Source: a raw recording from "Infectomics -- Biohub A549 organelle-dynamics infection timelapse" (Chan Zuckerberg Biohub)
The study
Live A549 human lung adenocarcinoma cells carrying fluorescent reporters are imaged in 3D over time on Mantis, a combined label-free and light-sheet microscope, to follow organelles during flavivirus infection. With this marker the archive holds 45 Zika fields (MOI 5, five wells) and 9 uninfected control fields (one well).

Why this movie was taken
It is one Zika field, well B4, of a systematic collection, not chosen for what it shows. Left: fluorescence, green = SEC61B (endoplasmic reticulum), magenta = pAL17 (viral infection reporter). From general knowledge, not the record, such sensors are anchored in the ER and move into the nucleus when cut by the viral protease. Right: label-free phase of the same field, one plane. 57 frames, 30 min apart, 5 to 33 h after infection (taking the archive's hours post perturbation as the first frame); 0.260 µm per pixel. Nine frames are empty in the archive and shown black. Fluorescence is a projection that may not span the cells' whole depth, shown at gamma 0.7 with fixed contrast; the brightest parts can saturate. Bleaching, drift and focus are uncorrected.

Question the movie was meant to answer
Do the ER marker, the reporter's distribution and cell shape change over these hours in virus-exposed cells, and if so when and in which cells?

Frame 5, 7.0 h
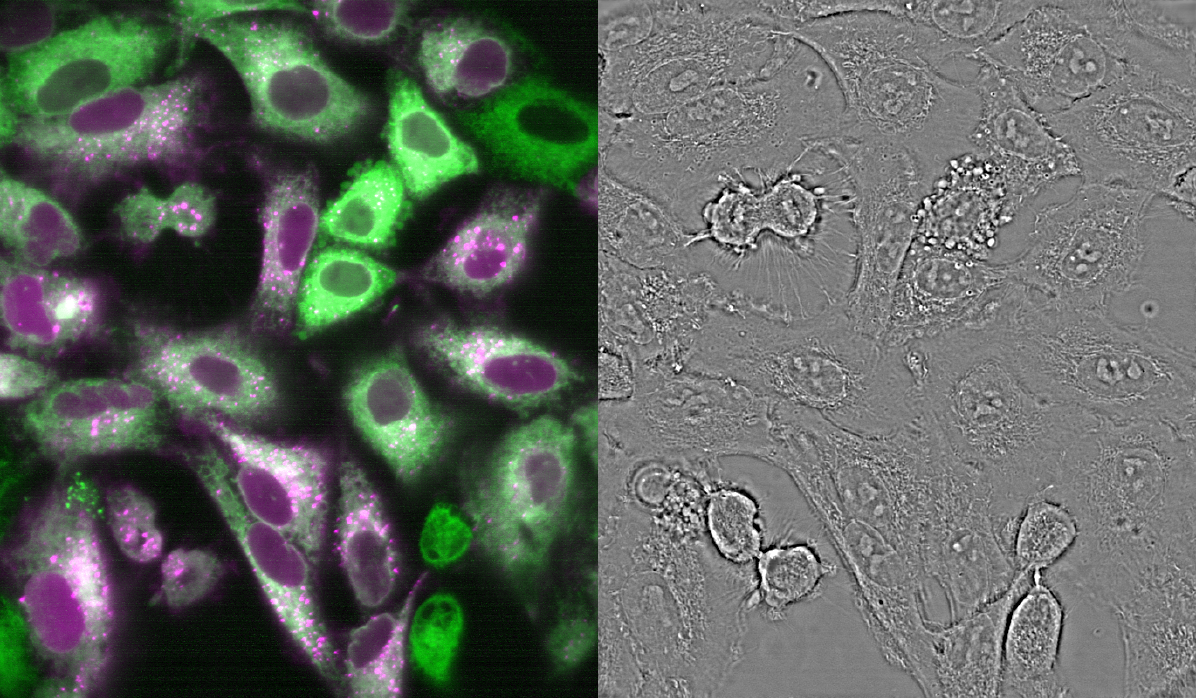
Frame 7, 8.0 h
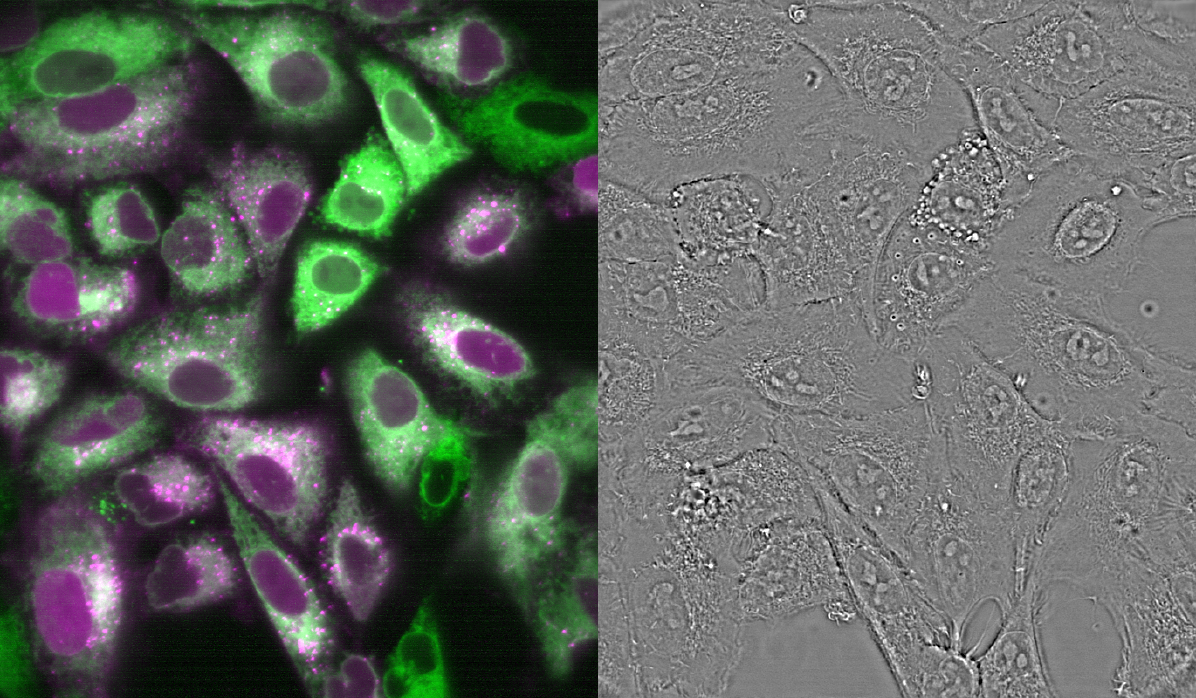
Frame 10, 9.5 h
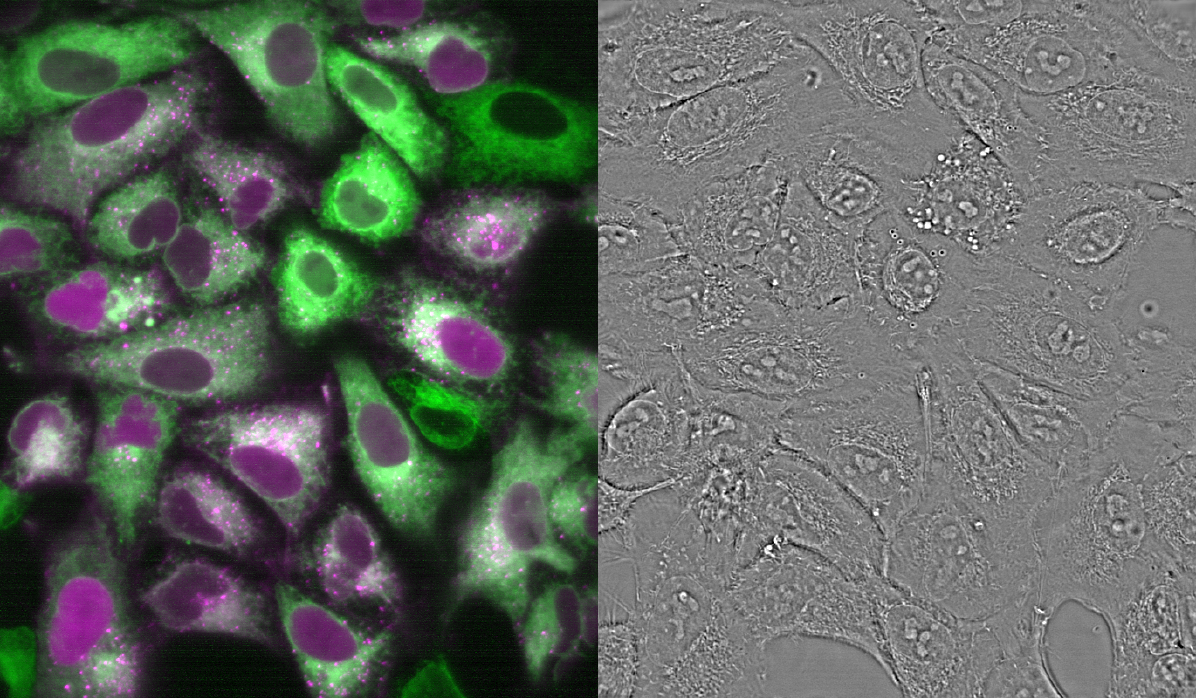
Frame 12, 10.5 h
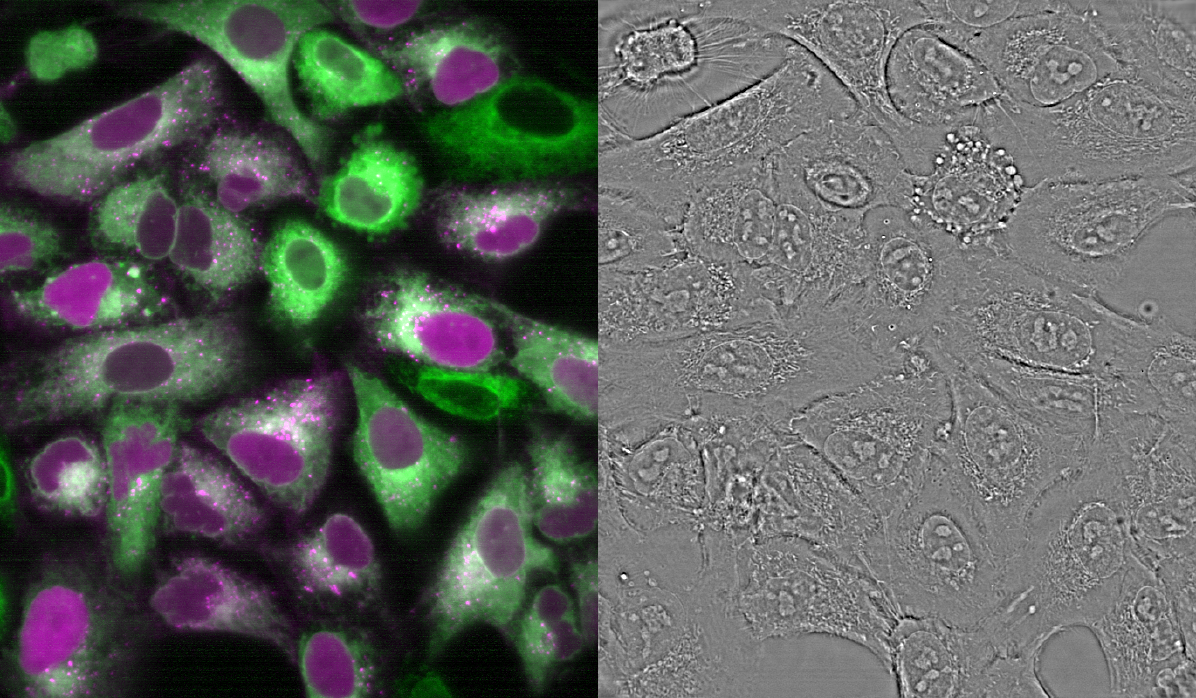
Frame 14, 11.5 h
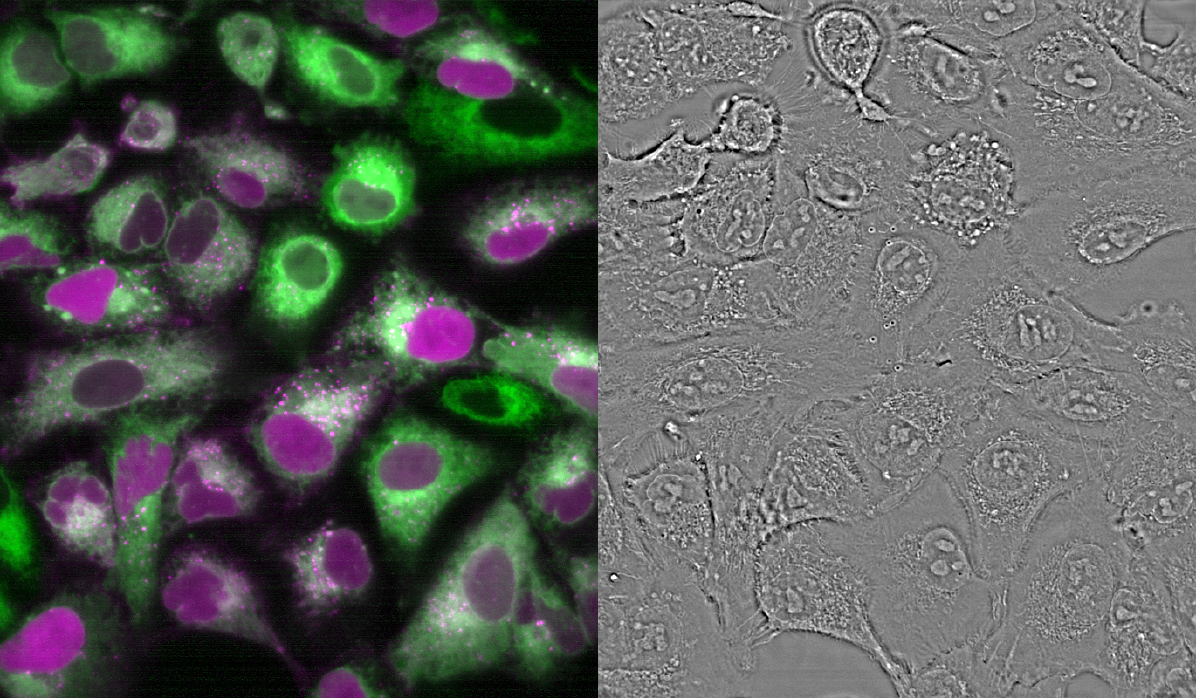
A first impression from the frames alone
Sister cells stay at the uninfected reporter ratio past 20 h, then shift within about 2.5 h of each other. Seen: the two daughters keep a diffuse SEC61B network and dark nuclei while cells around them shift at 8 to 14 h. They then raise nuclear pAL17 near 24 and 26.5 h. The unshifted cells sit together at the left, and one large spread cell never clearly shifts. Inference: a shared inherited state, a local antiviral response (A549 cells are known to be interferon-competent) or second-round infection from neighbours could give this pattern. An infection stalled before their mother's division is also possible. Sister agreement would separate inherited resistance from random late infection, but one pair is only an anecdote.

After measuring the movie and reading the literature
Sister cells show Zika reporter shift together
In Zika-exposed lung cancer cells, 13 of 14 followed pairs of daughter cells showed the viral-protease signal within two hours of each other or both never did, but only three of those pairs were late or unshifted, and the film cannot say whether they share a protective state, a late infection or a stalled one.

The tests that would settle cause, viral RNA or NS3 in unshifted sisters and blockade of interferon or second-round virus, cannot be run on a film. What follows is timing only.

After Zika exposure most cells in this field move the protease sensor into the nucleus by about 12 to 20 h. The observation is that two daughters of a division at 7 h stay unshifted past 20 h, then shift close together. It is there. Uninfected cells hold a nuclear/perinuclear ratio of 0.57-0.74 throughout; 1 of 63 control tracks crosses 1.5 and none crosses 2. The daughters sit at 0.5-0.9 from 8.5 to 21.5 h with normal cytoplasmic sensor, then cross 1.5 at 23.5 and 25.5 h, and 2 at 24.5 and 27.5 h. The spread cell never exceeds 1.29. But the left-hand neighbour divides at 15 h and its measurable daughter crosses at 22 h, nearer to one sister than the sisters are to each other. In this field lineage and locality are not separated.

I then followed 14 sister pairs in three wells. At ratio 1.5, 13 of 14 agree within 2 h; at ratio 2, 10 of 14 do, the rest 3-4 h apart. Mean gap is 1.2 h, against 8.7 h for unrelated cells of the field and 6.3 h (median 2.5 h) for those born within 2 h. Shuffling within field-and-birth strata gives p about 4e-4 to 1e-3. B2 is the strongest case: one pair born at 7.5 h shifts at 27 and 30.5 h beside cells shifted by about 13 h, and another born at 16 h never shifts to 33 h among shifted cells.

The evidence is narrower than those p values suggest. Beyond birth time it rests on 3 of 14 pairs, in two wells. Three early B2 pairs agree no better than unrelated cells born with them (2.7 against 3.0 frames), main mid-time pairs do so only at the lower threshold, and A3 has two pairs. Selection was unblinded, and two other Zika fields gave no usable pair.

The cause is inference. For early pairs, infection passed on by the mother is enough. For the three late or unshifted pairs a shared host state, a stalled inherited infection, or shared late exposure all remain. The projection could mix touching sisters but not produce flat controls and a late rise in separated nuclei.

No paper accompanies the record. The nearest paper opened, a dengue reporter study, timed single cells with a similar sensor; its returned passages hold no sister comparison. Heritable states shaping interferon and drug fates are known from abstracts. In this limited search I found no report of sister agreement in flavivirus timing.

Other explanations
1. Infection passed on by the mother, active or slow/stalled (about 27%, part of the above). For: simplest account of early pairs, which make up most of the 14. Against for the 3 late pairs: control-level N/C for about 13-20 h after division; not excluded, as no viral RNA or NS3 was seen.
2. Shared local exposure or second-round infection, no lineage effect (about 27%). For: in the main field two unrelated adjacent lineages shift at 22-25.5 h; sisters born together also stay close. Against: in B2, late sisters lie beside cells shifted 13 h or more earlier, and nearest unrelated tracks within 120 px differ by a median 6 h.
3. Local interferon protection alone (about 5%). For: interferon restricts Zika in A549 (PMC7290589, abstract). Against: protected and shifted cells interleave; no readout.
4. Coincidence or selection of a few late pairs (about 6%). For: 3 pairs, unblinded. Against: shuffles in checks.
5. Artefact (about 2%). The projection may omit depth and may mix touching sisters' rings, most relevant to B2 g and main a; averaging and the 0.260 µm scale could blur small nuclei. But the N/C rise is seen in well-spread separated nuclei, controls stay flat with the same projection and contrast, and sensor level is normal. Excerpting is not an issue: all 57 frames used, only frame 9 blank.

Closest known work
Nearest opened: PMC9640912 (passages read), dual ER/protease reporter for dengue in U2OS cells; nuclear reporter/ER ratio per cell over 20 h, half-maximum times, flat mock cells. Same: kind of sensor and measure. Left as new: comparison of sisters with unrelated neighbours, in Zika/A549; no such comparison in the passages returned.
Abstract only: PMC9910831, transiently heritable fates decide which mouse fibroblasts make interferon first; no virus timing in sisters.
PMC6299096, sister colon cancer cells share fate around cisplatin, not explained by proximity; same logic, drug instead of virus.
PMC6039982, lineage-correlated A549 fates under a toxin; no virus.
PMC7290589, interferon restricts Zika in A549 more than 100-fold; plausibility only.
PMC10374626, cell state predicts HSV-1 progression; no lineage in the abstract.

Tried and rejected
- Automatic sister detection from track starts: mostly false; replaced by divisions picked by eye and hand waypoints checked on strips.
- First tracks of B2 a and g were incomplete or merged sisters; retracked from a check.
- Dropped: A3 f (born shifted), main i and B2 f (short or edge-cut), A4 a (one sister lost), main c (sister cropped). None was dropped for disagreeing.
- Main-field lateness as purely lineage: rejected, the neighbouring lineage shifts at about the same time.
- Agreement among early B2 pairs beyond birth time: not found (2.7 against 3.0 frames).
- One call failed on syntax.

